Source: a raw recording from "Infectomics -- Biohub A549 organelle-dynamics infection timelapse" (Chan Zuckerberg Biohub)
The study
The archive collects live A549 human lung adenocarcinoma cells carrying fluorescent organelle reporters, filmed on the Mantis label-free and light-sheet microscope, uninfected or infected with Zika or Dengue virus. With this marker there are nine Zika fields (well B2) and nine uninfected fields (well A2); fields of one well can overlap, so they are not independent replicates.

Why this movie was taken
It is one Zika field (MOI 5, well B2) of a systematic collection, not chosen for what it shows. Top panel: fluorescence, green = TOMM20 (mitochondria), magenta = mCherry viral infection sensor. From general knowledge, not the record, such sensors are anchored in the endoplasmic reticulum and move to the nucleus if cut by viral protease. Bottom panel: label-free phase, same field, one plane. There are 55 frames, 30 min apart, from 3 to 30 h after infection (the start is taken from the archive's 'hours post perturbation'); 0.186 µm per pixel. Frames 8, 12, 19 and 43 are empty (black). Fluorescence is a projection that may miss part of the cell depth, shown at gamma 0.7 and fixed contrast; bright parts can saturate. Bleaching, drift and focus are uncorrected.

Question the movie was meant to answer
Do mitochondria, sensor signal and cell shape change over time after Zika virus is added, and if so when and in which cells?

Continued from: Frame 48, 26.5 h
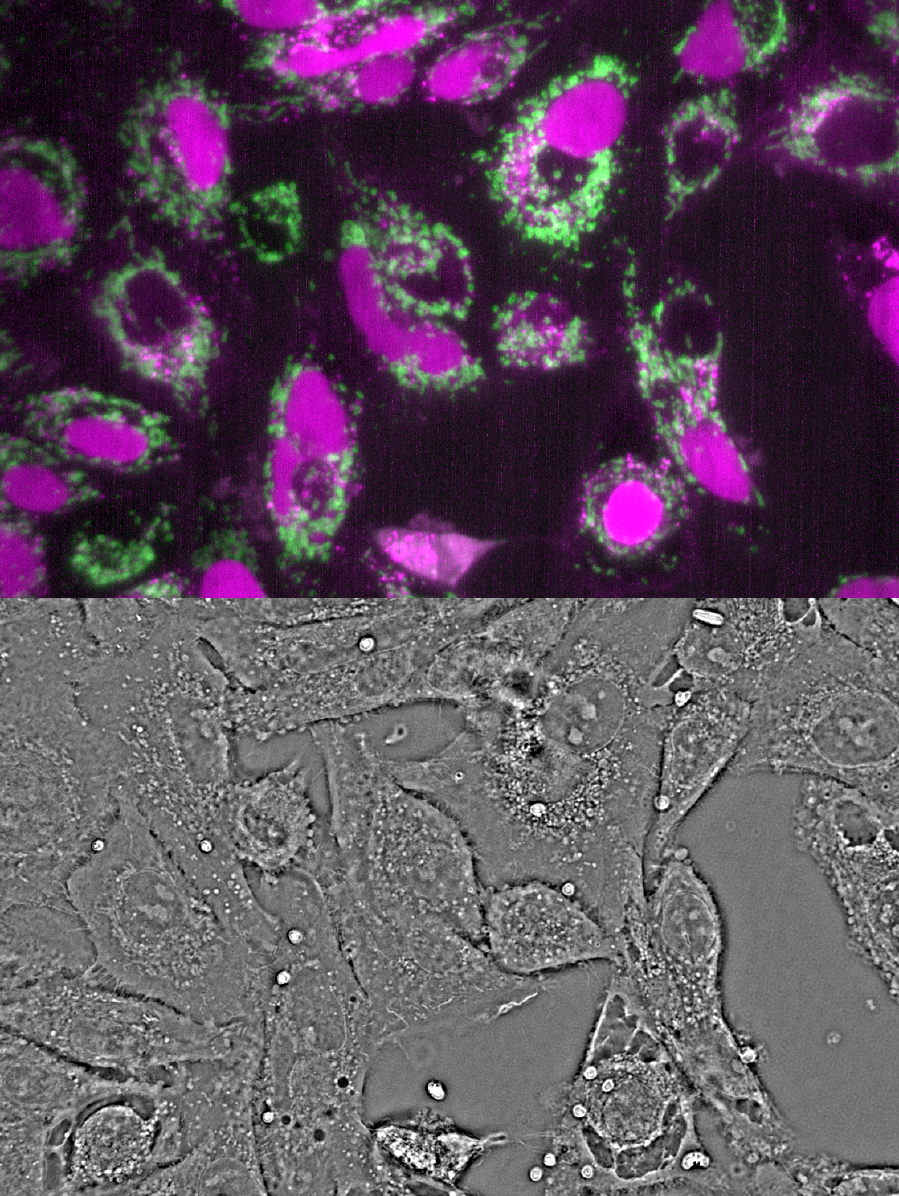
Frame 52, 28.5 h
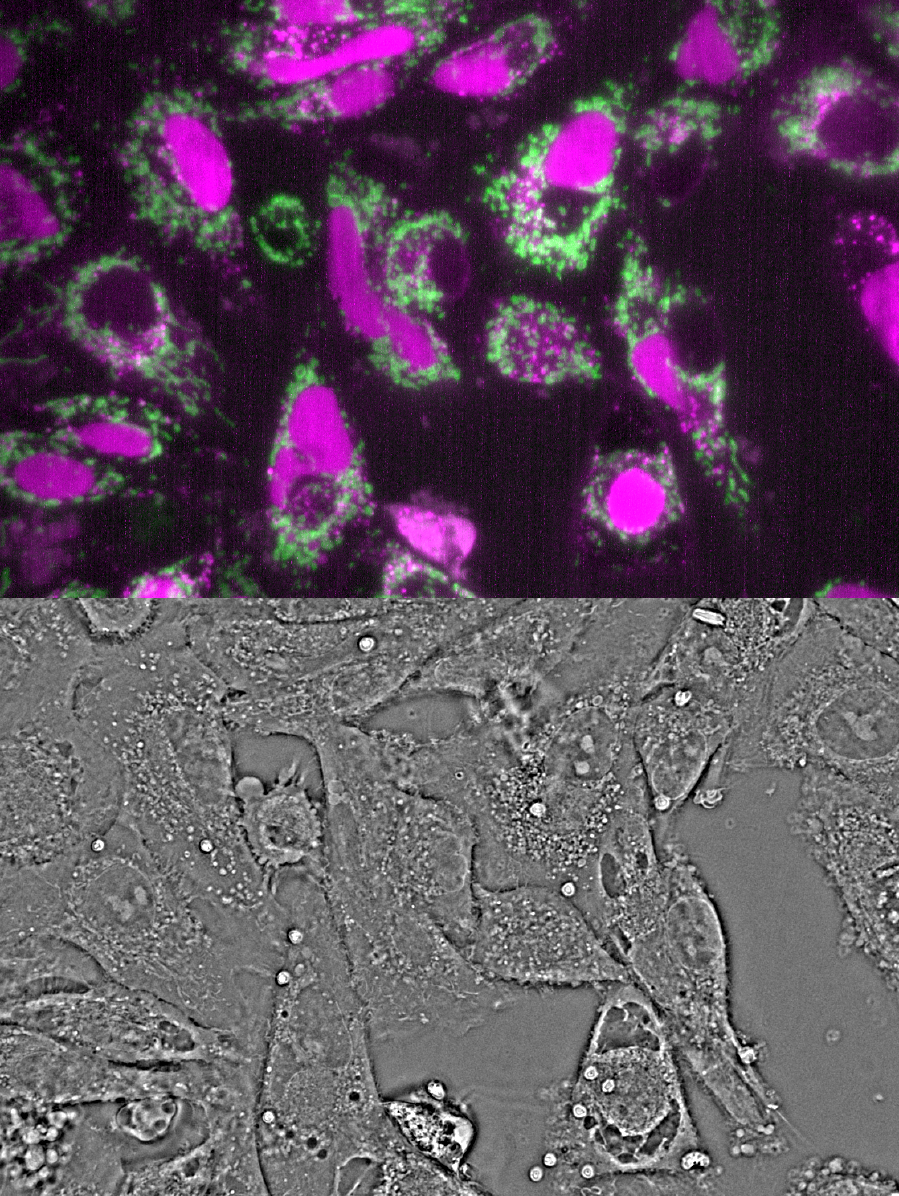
Cell loss now reaches the lower corner of the sheet. By 28.5 h a bubbly mass with mCherry haze replaces a nuclear-mCherry cell, suggesting lytic or late apoptotic death. The rounded, TOMM20-bright cell beside it, long surrounded by clear vacuoles, keeps its mitochondrial cluster through 28.0 h, then shows a small lobed body and faint TOMM20 haze. Death is likely, though detachment out of focus could look similar. That cell never carried appreciable sensor, so its loss neither supports nor weakens a link to protease activity; it does show that vacuolation can precede collapse.

The saturated edge cell holds large vacuoles at both ends around an intact nucleus and beaded mitochondria, so it tolerates vacuolation for now. The failed lower-border cell stays condensed.

In the slender neighbouring cell, the mCherry nucleus slides back beside its neighbour's dark nucleus, leaving mitochondria trailing in an anchored tail, probably through actomyosin or motor pulling. The small TOMM20-bright cell stays rounded without dividing and gains a bleb, favouring stress over normal mitosis.

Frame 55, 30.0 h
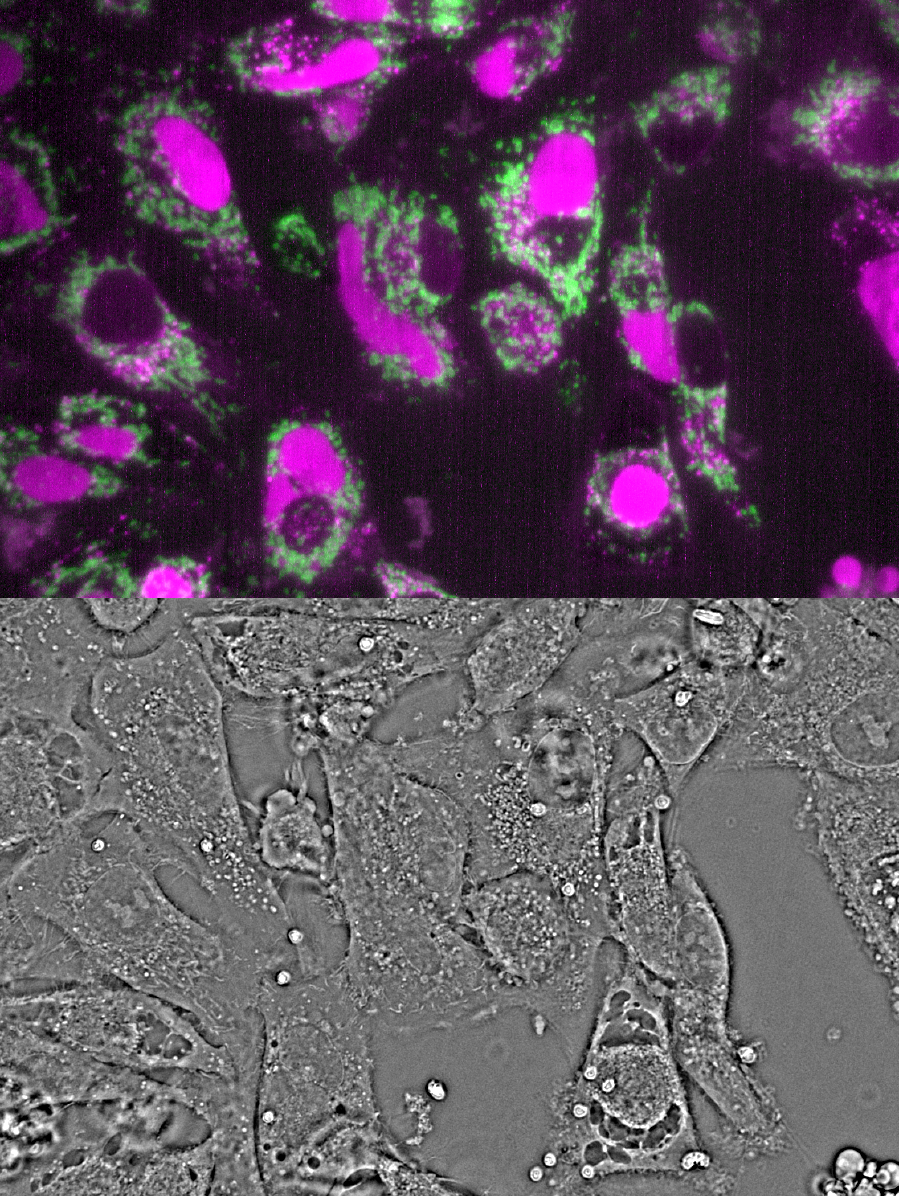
Cells are still being lost at the end of the recording, yet the strongest sensor-positive cell survives. The failed lower-border cell stays dense through 29.0 h, then breaks up or detaches between 29.5 and 30.0 h, leaving a faint mCherry scrap. That confirms its death. In the lower-right corner, where a sensor-positive cell sat, mCherry-filled blebs are clear by 30.0 h, probably apoptosis, though the border cuts the cell off.

The small sensor-poor cell becomes more irregular as its mitochondrial ring breaks into clumps, favouring failure. A central cell that carries sensor but kept a dark nucleus draws in from 29.0 h with a ruffled or blebbing edge and rounds, shedding TOMM20-positive fragments as it retracts. Early mitosis or stress remains possible.

The saturated edge cell keeps its nucleus, beaded mitochondria and vacuoles, and new clear vacuoles open beside the nucleus of a sensor-positive cell in the lower corner. Overall, the sensor rises cell by cell, and no nuclei fill comparably in three uninfected fields at this time, which supports a Zika-dependent signal. Vacuolation and death also reached a cell that could not report, and rounding needs no sensor activation, so viral causation of the deaths stays unproven.

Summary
These A549 cells migrate, divide and continually rebuild their mitochondrial networks, while Zika presumably replicates on the ER. If the sensor works as supposed, viral protease frees mCherry from the ER to enter nuclei. From 3 to 6 h nuclei stay dim while cells crawl, and one already-sick cell dies. One edge cell's nucleus starts to brighten at about 7 h, is nearly four times its early level by 12.5 h and reaches the recording's ceiling by about 18 h; other nuclei follow from about 9 h. Most are bright by 30 h, though some sensor-carrying neighbours stay dark and one TOMM20-bright lineage carries almost no sensor. Sensor-positive, sensor-dark and sensor-poor cells divide between 10 and 24.5 h; mitosis scatters mitochondria and briefly disperses nuclear sensor. The edge cell grows large vacuoles from about 22.5 h yet survives. Probable deaths accumulate from 19 h, mostly in sensor-positive cells. Mitochondria are largely threadlike at 3 to 7 h and more beaded late, in sensor-positive and sensor-dark cells alike.

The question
For the sensor the answer is largely yes. Nuclear mCherry rises cell by cell, starting at about 7 h in the first cell: compare 6.0 h with 9.0, 12.5, 18.0 and 30.0 h. A second field of the same well brightens similarly, whereas in three uninfected fields nuclei stay close to their early level through 30 h, so the filling depends on Zika treatment; cleavage is the likeliest mechanism, but increased expression could contribute. Saturation hides late differences, and part of the brightening between 23.5 and 24.5 h coincides with a brightness gain also seen in uninfected fields. Mitochondria change too, but rings were present at 3 h, fragments appear in sensor-dark and dividing cells, and uninfected cells also look more punctate late, so this is not clearly viral. Migration and mitosis change cell shape in both conditions. Large clear vacuoles were not seen in the uninfected fields at late times, but here they form in a sensor-saturated cell and in one that cannot report. Attributing vacuolation and death to infection of particular cells needs an independent viral marker.

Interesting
1. Sensor-positive cells still divide, and their daughters regain nuclear signal (17.5 to 20.0 h and 22.0 to 24.5 h). Infection may not block mitosis and could pass to daughters. The inheritance is fairly certain; infection is not. Lineage tracking with viral RNA or NS3 staining would test this, since daughters could simply inherit already-cleaved sensor.

2. Some bright nuclei become crescent-shaped, beside a rounded zone edged by mitochondria or dotted with mCherry (upper cell from 23.5 h, lower interior cell from 24.5 h, central cell late). In A549 cells, Zika replication vesicles are known to gather on one side of the nucleus (PMC13288479), so these could be replication sites. Crowding, overlapping nuclei or, in the upper cell, an engulfed remnant could look similar, and hollows also occur in some uninfected cells. My confidence is low to moderate; 3D imaging with double-stranded RNA and ER markers would help.

3. Large vacuoles surround the edge cell's nucleus for hours without death, while the sensor-poor corner cell vacuolates from 23.5 h and is lost by 28.5 h. Zika causes paraptosis-like vacuolation in other cells (PMC7508361), so ER swelling is plausible. The vacuoles are clear but their origin is not, and small dark vacuoles occur early and in uninfected cells. ER and endosome markers, plus protease inhibition, could distinguish the causes.

